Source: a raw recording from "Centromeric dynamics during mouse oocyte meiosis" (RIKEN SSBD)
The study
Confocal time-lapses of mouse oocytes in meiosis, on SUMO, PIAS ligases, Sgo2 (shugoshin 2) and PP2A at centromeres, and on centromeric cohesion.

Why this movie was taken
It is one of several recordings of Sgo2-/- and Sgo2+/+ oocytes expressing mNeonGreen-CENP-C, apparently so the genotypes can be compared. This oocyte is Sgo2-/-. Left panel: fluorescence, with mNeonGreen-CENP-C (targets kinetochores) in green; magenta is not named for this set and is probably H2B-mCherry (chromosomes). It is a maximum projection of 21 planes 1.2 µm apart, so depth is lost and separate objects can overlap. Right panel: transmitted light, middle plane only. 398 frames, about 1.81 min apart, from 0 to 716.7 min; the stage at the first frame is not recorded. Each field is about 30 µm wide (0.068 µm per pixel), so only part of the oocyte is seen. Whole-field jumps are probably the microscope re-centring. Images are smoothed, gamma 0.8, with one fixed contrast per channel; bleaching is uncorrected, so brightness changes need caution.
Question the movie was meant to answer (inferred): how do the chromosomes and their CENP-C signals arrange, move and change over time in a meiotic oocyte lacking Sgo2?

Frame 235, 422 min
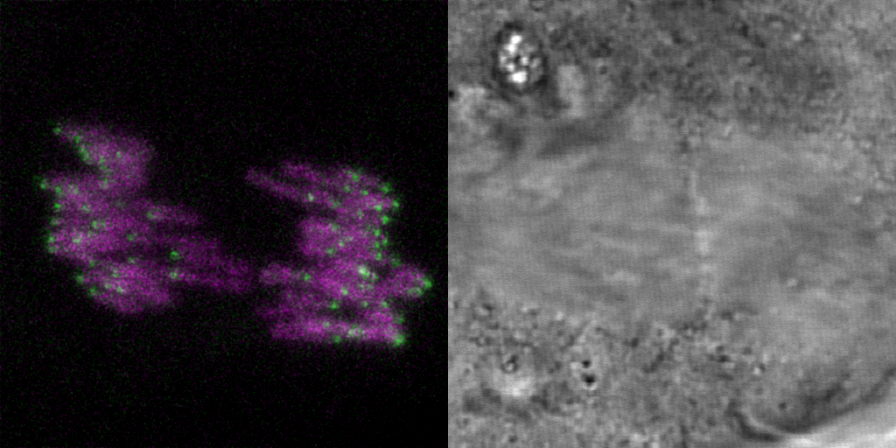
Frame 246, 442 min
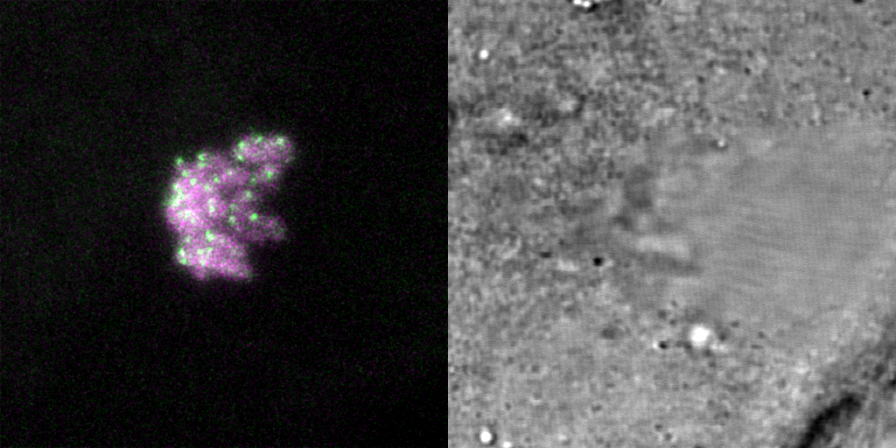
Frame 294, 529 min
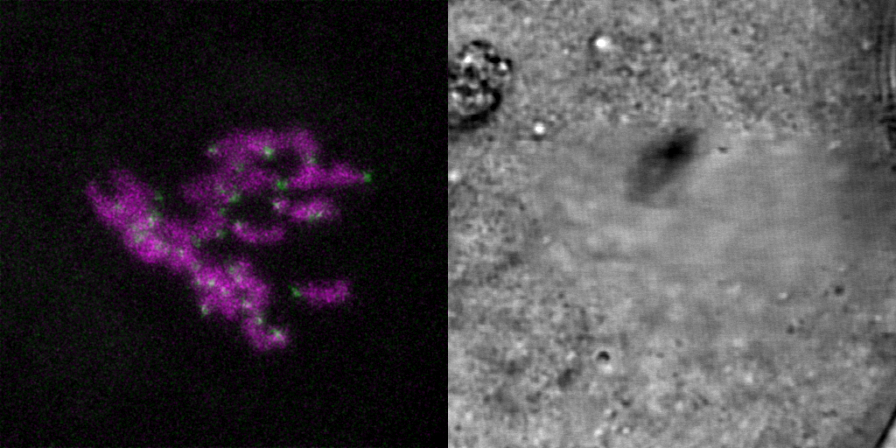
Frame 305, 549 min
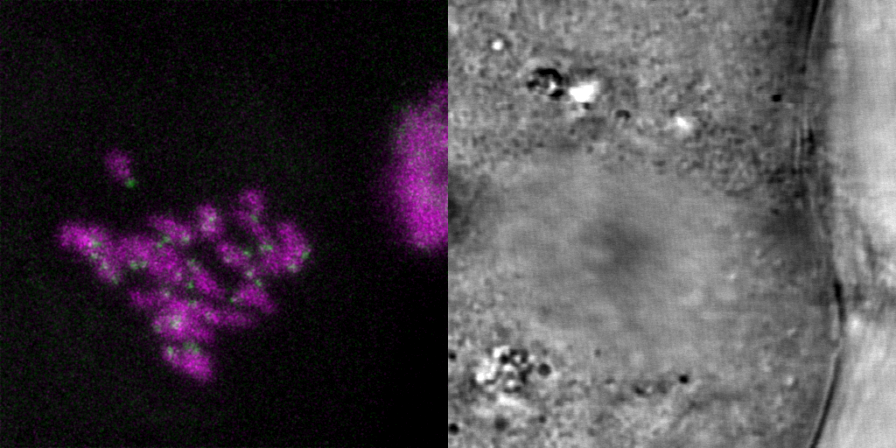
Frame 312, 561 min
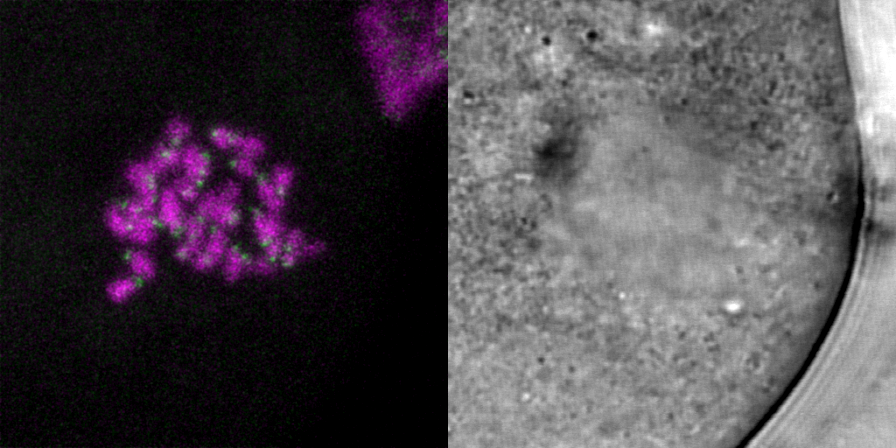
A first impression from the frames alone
CENP-C spreads transiently over all chromatin between the two meiotic divisions. Seen: the diffuse CENP-C-channel signal rises from anaphase I onset, peaks near 455 to 465 min, falls steeply between 500 and 515 min and is back at its metaphase level by 529 min, while chromosomes stay condensed. Notes record more than a threefold change relative to the chromatin marker, with the rise also in Sgo2+/+. Inference: it may be a natural readout of the low-Cdk1 window, and its function is not explained by the background. Overexpressed fusion protein could exaggerate it.

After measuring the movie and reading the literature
CENP-C tag coats whole chromosomes between meiotic divisions
In all four mouse eggs filmed through the first meiotic division, with or without the protein Sgo2, an added fluorescent centromere protein (CENP-C) that normally marks small spots coated whole chromosomes as they separated, and in both eggs filmed long enough it came off again before the end of the movie.

What cannot be said comes first: this is an injected fusion, no unfused tag or kinase test exists in the dataset, and the source paper could not be opened. Cause and relevance to endogenous CENP-C are therefore untested.

What is seen is solid. In metaphase the mNeonGreen-CENP-C signal is mainly small kinetochore spots. In this Sgo2-/- oocyte, as homologues separate, green appears along the arms, plateaus near 458 min, drops steeply between 500 and 515 min and is back at the metaphase level by 529 min. The first reader's timing and size hold.

Maximum projection and compaction could have made this, because magenta also brightens about twofold. Comparing only non-kinetochore pixels of the same magenta brightness, the green/magenta ratio still rises 4.6-fold, or 3.7-fold without gamma correction. Bleed-through is ruled out by a recording in which magenta more than doubles while diffuse green stays flat. Saturation makes the peak value approximate.

The coat appears in 4 of 4 oocytes whose anaphase I was recorded: two Sgo2-/- (4.6- and 3.6-fold) and two Sgo2+/+ (2.4-fold; 1.7-fold, noisy, at the end of a truncated movie). The largest comparable fluctuation in the two oocytes that never divide is 1.32-fold. Both separating sets are coated, and both are mainly spots again later in the two movies where this can be seen. The coat does not need loss of Sgo2; whether Sgo2 changes its size cannot be judged from different sessions.

The return is less uniform than the first report implies. In the main oocyte the coat is largely gone before the chromosomes are stretched on the new spindle. In the Sgo2+/+ oocyte it declines gradually over about 100 min, and one Sgo2-/- movie ends with it still present. No cytoplasmic depletion was detected, although that measure is weak.

The best reading is that the fusion binds nucleosomes generally when M-phase kinase activity is low and is released as it returns. SUMO- or Aurora-dependent recruitment, with overexpression supplying the excess, would look much the same. CENP-C's contact with the nucleosome acidic patch makes general binding plausible.

The nearest paper opened filmed the same fusion and unfused mNeonGreen from GVBD to metaphase II; its retrieved text mentions no coat, but its videos were not viewable. Ten searches found no report of it. The source paper's own stills may show it. What remains new, on this evidence, is the transient coat and its timing.

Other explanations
1) Projection, compaction or depth: excluded as the main cause. Maximum projection can brighten stacked chromatin, and magenta itself rises about 2-fold in main, but matched-magenta pixels still rise 2.4- to 4.6-fold in the three developed cases. Smoothing and fixed contrast cannot make a reversible ratio change. 2) Magenta bleed-through: excluded; in 180129_L7 magenta more than doubles with diffuse green flat. 3) Gain or bleaching: unlikely; reversible, and at different clock times tied to anaphase (main 418 min, 160922_L6 about 576, L3 about 242). 4) Overexpression: excess fusion occupying chromatin when conditions allow; about 0.4 that it is needed for the visible amount; not testable here and compatible with a cell-cycle gate. 5) The tag itself: about 0.07; no unfused-tag movie. 6) SUMO- or Aurora-dependent recruitment rather than Cdk1: about 0.2; not separated by these data. 7) Consequence of Sgo2 loss: its occurrence is not, since 2 of 2 Sgo2+/+ oocytes entering anaphase show it. The fold is larger in the two Sgo2-/- (4.6, 3.6) than in the one complete Sgo2+/+ (2.4); sessions, expression and display contrast differ, so a modulating effect of Sgo2 is neither shown nor excluded.

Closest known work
Nearest opened: PMC13679647 (passages read). Same: mNeonGreen-CENP-C from injected mRNA in mouse oocytes, filmed GVBD to metaphase II, with unfused mNeonGreen controls. Different: retrieved passages describe kinetochore localisation and do not mention chromatin-wide signal after anaphase I; its videos were not seen and could settle the tag question. What is left as new: the transient coat and its timing. PMC8013787 (passages read): mScarlet-CenpC from GVBD to metaphase II in Fig EV5A, used as a kinetochore marker; no coating mentioned in retrieved passages. PMC5472775 (passages read): CENP-C contacts the nucleosome acidic patch; gives a means, not the timing. PMC10721191 (abstract only): dynamic prophase CENP-C in Drosophila oocytes. PMC3531500 (abstract only): timing of centromere assembly in Drosophila meiosis. PMC7438335 (abstract only): BAF binds chromatin on dephosphorylation at mitotic exit, the same kind of behaviour in another protein. PMC10172491 (passages read): SUMO review, no such observation in retrieved passages. PMC6680117 and PMC12871464 (opened, no CENP-C match). A 2019 JCB paper on Cdk1 phosphorylation of CENP-C (from memory) was not in the collection: a lead only.

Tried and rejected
Whole-mask green/magenta ratio as the only measure (magenta also brightens with compaction; matched-brightness pixels used as well). Summed fluorescence as a recruitment count (depth, out-of-frame sister set and saturation). Kinetochore spot contrast across the window (saturated). Cytoplasmic green as a test of depletion (main ring 0.006-0.007 before, 0.013-0.016 during and after: no depletion seen, but near background and position-dependent), so a shift from the cytoplasm is not shown. A fast switch-off as a general feature (seen in main, not in L3). A check returned only the first movie and was rerun as a check.

